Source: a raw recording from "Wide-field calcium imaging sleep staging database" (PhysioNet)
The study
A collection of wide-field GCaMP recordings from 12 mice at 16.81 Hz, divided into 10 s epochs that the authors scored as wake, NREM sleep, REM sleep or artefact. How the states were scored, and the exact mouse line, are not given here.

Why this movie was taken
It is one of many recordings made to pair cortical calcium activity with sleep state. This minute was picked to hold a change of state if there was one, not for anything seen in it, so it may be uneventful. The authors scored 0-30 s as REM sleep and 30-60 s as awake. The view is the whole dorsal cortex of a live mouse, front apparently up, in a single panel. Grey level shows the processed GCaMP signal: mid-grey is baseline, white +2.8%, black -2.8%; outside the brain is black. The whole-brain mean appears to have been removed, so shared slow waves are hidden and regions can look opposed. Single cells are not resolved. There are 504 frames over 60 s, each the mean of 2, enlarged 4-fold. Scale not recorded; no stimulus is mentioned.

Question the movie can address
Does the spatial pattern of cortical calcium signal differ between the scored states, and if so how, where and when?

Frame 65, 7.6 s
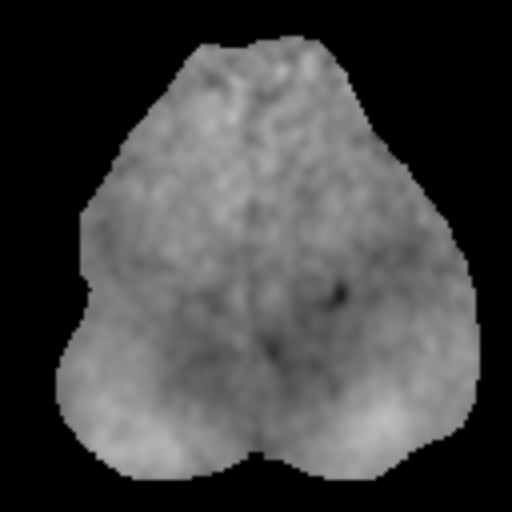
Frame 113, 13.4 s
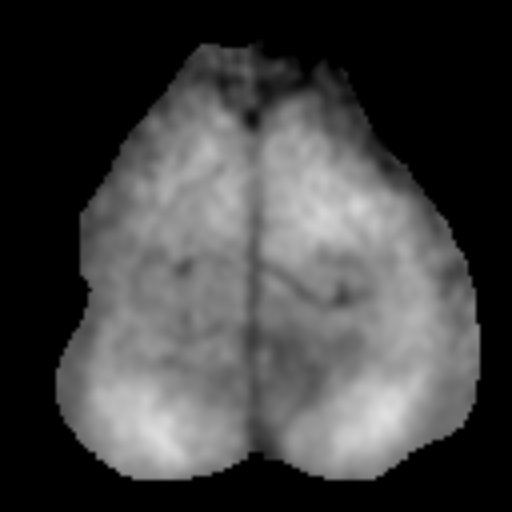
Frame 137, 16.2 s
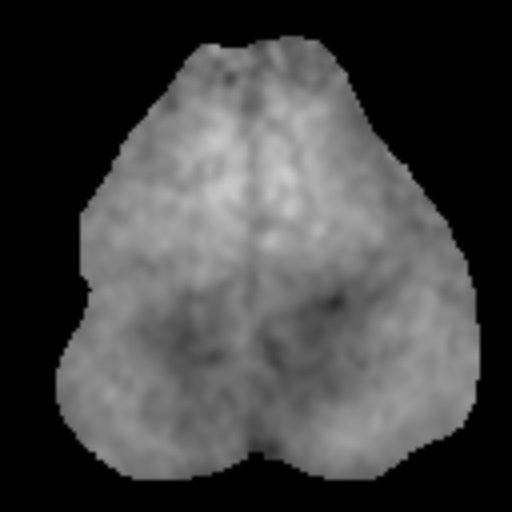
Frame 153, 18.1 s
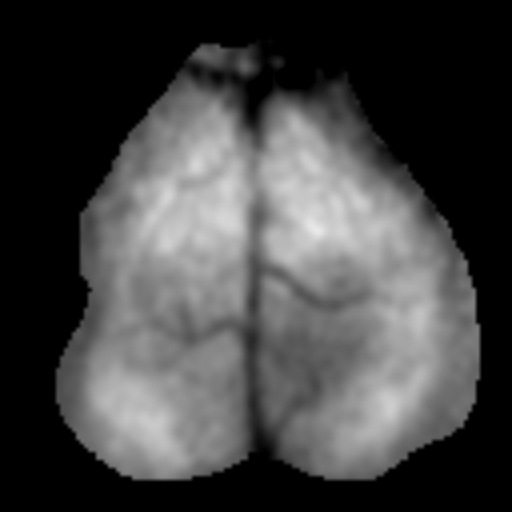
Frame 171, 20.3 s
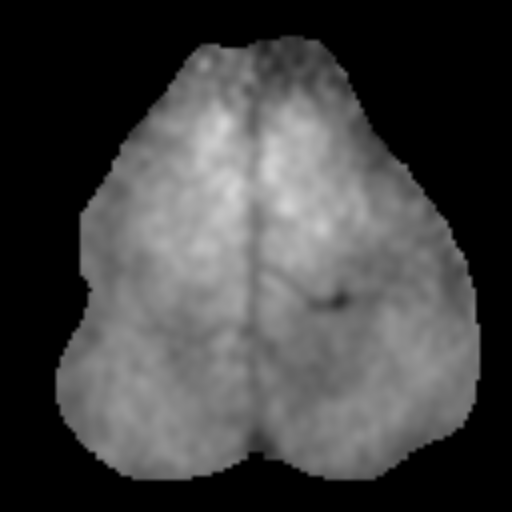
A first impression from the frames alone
A small parasagittal retrosplenial locus is dark in scored REM, bright in late wake, and opposite to the adjacent sinus. Seen: a short oblique streak at what looks like one fixed site is darker than its surroundings at 6.8-8.5, 16.2, 20.5, 22.2 and 27.7-29.0 s. A bright spot or streak lies at about the same site at 53.0, 54.6, 56.4, 59.2 and 59.9 s. Its sign is often opposite to the sinus: dark at 28.9-29.0 s while the sinus is bright, and bright at 53-59.9 s while the sinus is dark. A shift in the removed brain-wide mean would move both the same way, so it cannot explain this. Known: vessels lack GCaMP, and blood absorbs excitation and emission light. Inference: this is probably a small pial artery or bridging vessel, wider or fuller in REM and narrower in wake, so it could report arterial tone separately from venous volume. A tiny retrosplenial neuronal focus is less likely given the streak shape. The notes do not describe it.

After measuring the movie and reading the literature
Small vessel-like streak changes sign, not a sleep marker
In one recorded waking from REM sleep, a tiny fixed streak beside the midline of one mouse's cortex turns from dark to bright, but it stays dark for about ten seconds after waking and makes a similar swing in another minute without REM, so it is probably an ordinary surface vessel (not tested directly) rather than a marker of sleep state.

The first reader saw a streak beside the posterior midline sinus that was dark in scored REM, bright in late wake, and opposite in sign to the sinus. Whether it is a vessel, and why it changes, cannot be tested here: there is no raw image or haemoglobin channel, and only one REM-to-wake transition in this mouse.

The streak is real and sits at one site, running obliquely from about (67,86) to (70,92) on the native grid. Its change from 28-36 s to 52-60 s is the largest of 7118 interior pixels, 1.03%. The peak stays put at four filter scales and in the unfiltered profile, so filtering or uniform mean subtraction did not make it. A first-order shift explains 2% of the change map, but the phase centroids differ by up to 3 pixels and local motion is not excluded.

It does not follow the scored state. It is dark in 30 of 30 one-second bins of REM, but also in 10 of 10 of the first wake epoch, 2 of 10 of the second and 0 of 10 of the third. The larger right pial vessel changed sign at 29 s, the streak at 41 s. The pattern recurs in 2 of 3 other movies of this mouse, each matched by only 1 of 277 other places; it is absent in Ms5_fc1. Ms5_fc2 has no REM, yet the site goes from dark in 10 of 10 bins to 0 of 10 between two wake epochs. Ms5_fc10 leans towards darker REM (22 of 30 bins, NREM 14 of 30), but two NREM epochs differ by the same pattern.

Opposition to the sinus is not specific: opposite sign in 13 of 30 REM bins and 22 of 30 wake bins. Fast opposition (r = -0.86) is equalled or exceeded at some of the matched flank sites, 5 of 43. Only the slow drift is particular to the streak.

The likeliest explanation, by inference, is blood absorption in a small surface vessel, a contamination known from GFP imaging (PMC12119086). Arterial tone is a weaker reading: arteries widen in REM (PMC9941497), but arterioles recover within a few seconds of waking (PMC7758068). Veins near the sinus can follow their own course in movement (PMC11931294). A neuronal focus is unlikely from the shape, and published retrosplenial activity rises in REM (PMC9653484).

What remains new is small: a slow time course at one site, in one transition. Haemoglobin reflectance and more awakenings from REM would decide it.

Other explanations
1. Pial artery reporting REM and wake tone (the reader's reading), about 12%, counted apart from the 70% above. For: dark in 30 of 30 REM bins here and 22 of 30 in fc10 against 14 of 30 in NREM; REM dilation and constriction on waking are established (PMC9941497, PMC7758068). Against: still dark in 10 of 10 bins of the first 10 s of wake, whereas arterioles recover within a few seconds; same swing within wake in fc2; absent as a state effect in the NREM part of fc10, which varies as much.
2. Motion or misregistration at a vessel edge, about 13%. For: centroid offset up to 3 px; one block shift of 0.35 px at the time of arousal; bright frontal-edge events in wake. Against: first-order shift fit explains 2%; other block shifts mostly at or below 0.15 px. Both tests use processed maps without raw baseline contrast, so local or out-of-plane motion is not excluded.
3. Tiny retrosplenial neuronal focus, about 5%. For: bright phase lies in a bright retrosplenial field; the left mirror site varies with it (r = 0.47, fast 0.74), though shared sinus leakage would also give that. Against: streak shape; retrosplenial cortex is more active in REM in PMC9653484, opposite in sign, though mean removal weakens this.
4. Filtering or mean removal alone, under 3% for the swing, since uniform subtraction leaves local contrast unchanged and the unfiltered profile shows it. It does account for much of the apparent opposition to the sinus.

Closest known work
Nearest: PMC7758068 (opened): blood volume and arteriole diameter rise in REM and fall within a few seconds of waking. Same: REM/wake vascular change in mouse cortex. Differs: measured vessels directly; faster than this streak. What is left as new is only a slow, unexplained time course at one small site in one transition.
PMC9941497 (opened): pial arteries dilate in REM and constrict on awakening, by two-photon. Same sign. Differs: identified arteries, somatosensory cortex.
PMC12119086 (opened): blood absorption changes apparent GFP fluorescence in widefield and two-photon imaging. Same proposed mechanism. Differs: no sleep.
PMC11931294 (opened): veins draining to the sagittal sinus and meningeal veins lose haemoglobin early in locomotion, on a different course from cortical vessels. Differs: locomotion, reflectance.
PMC9653484 (opened): widefield calcium through sleep with vessels masked out; retrosplenial activity raised in REM. Differs: vessels not analysed.
PMC4181491 (abstract only): most dural vessels constrict in locomotion.

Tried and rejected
Contrast with sites 15 px above and 13 px below gave stronger apparent sinus opposition; rejected because the upper site crosses the right pial vessel. High-passed anticorrelation with the sinus rejected as specific. The first fc2 null (0 of 288) did not allow for picking the block pair afterwards; replaced by the selection-matched null, 1 of 277. My first reading that fc10 lacks the site was wrong: the plain state map misses it, but the pattern is there between blocks, r = 0.82. Comparing each place with its own pattern is a weaker test: fc10 does not stand out (19% of places as high), fc2 does (2%). Block shifts on processed maps are biased to zero by fixed pattern. Ms12 and Ms9 compared by eye only. Restoring the removed mean was not possible.

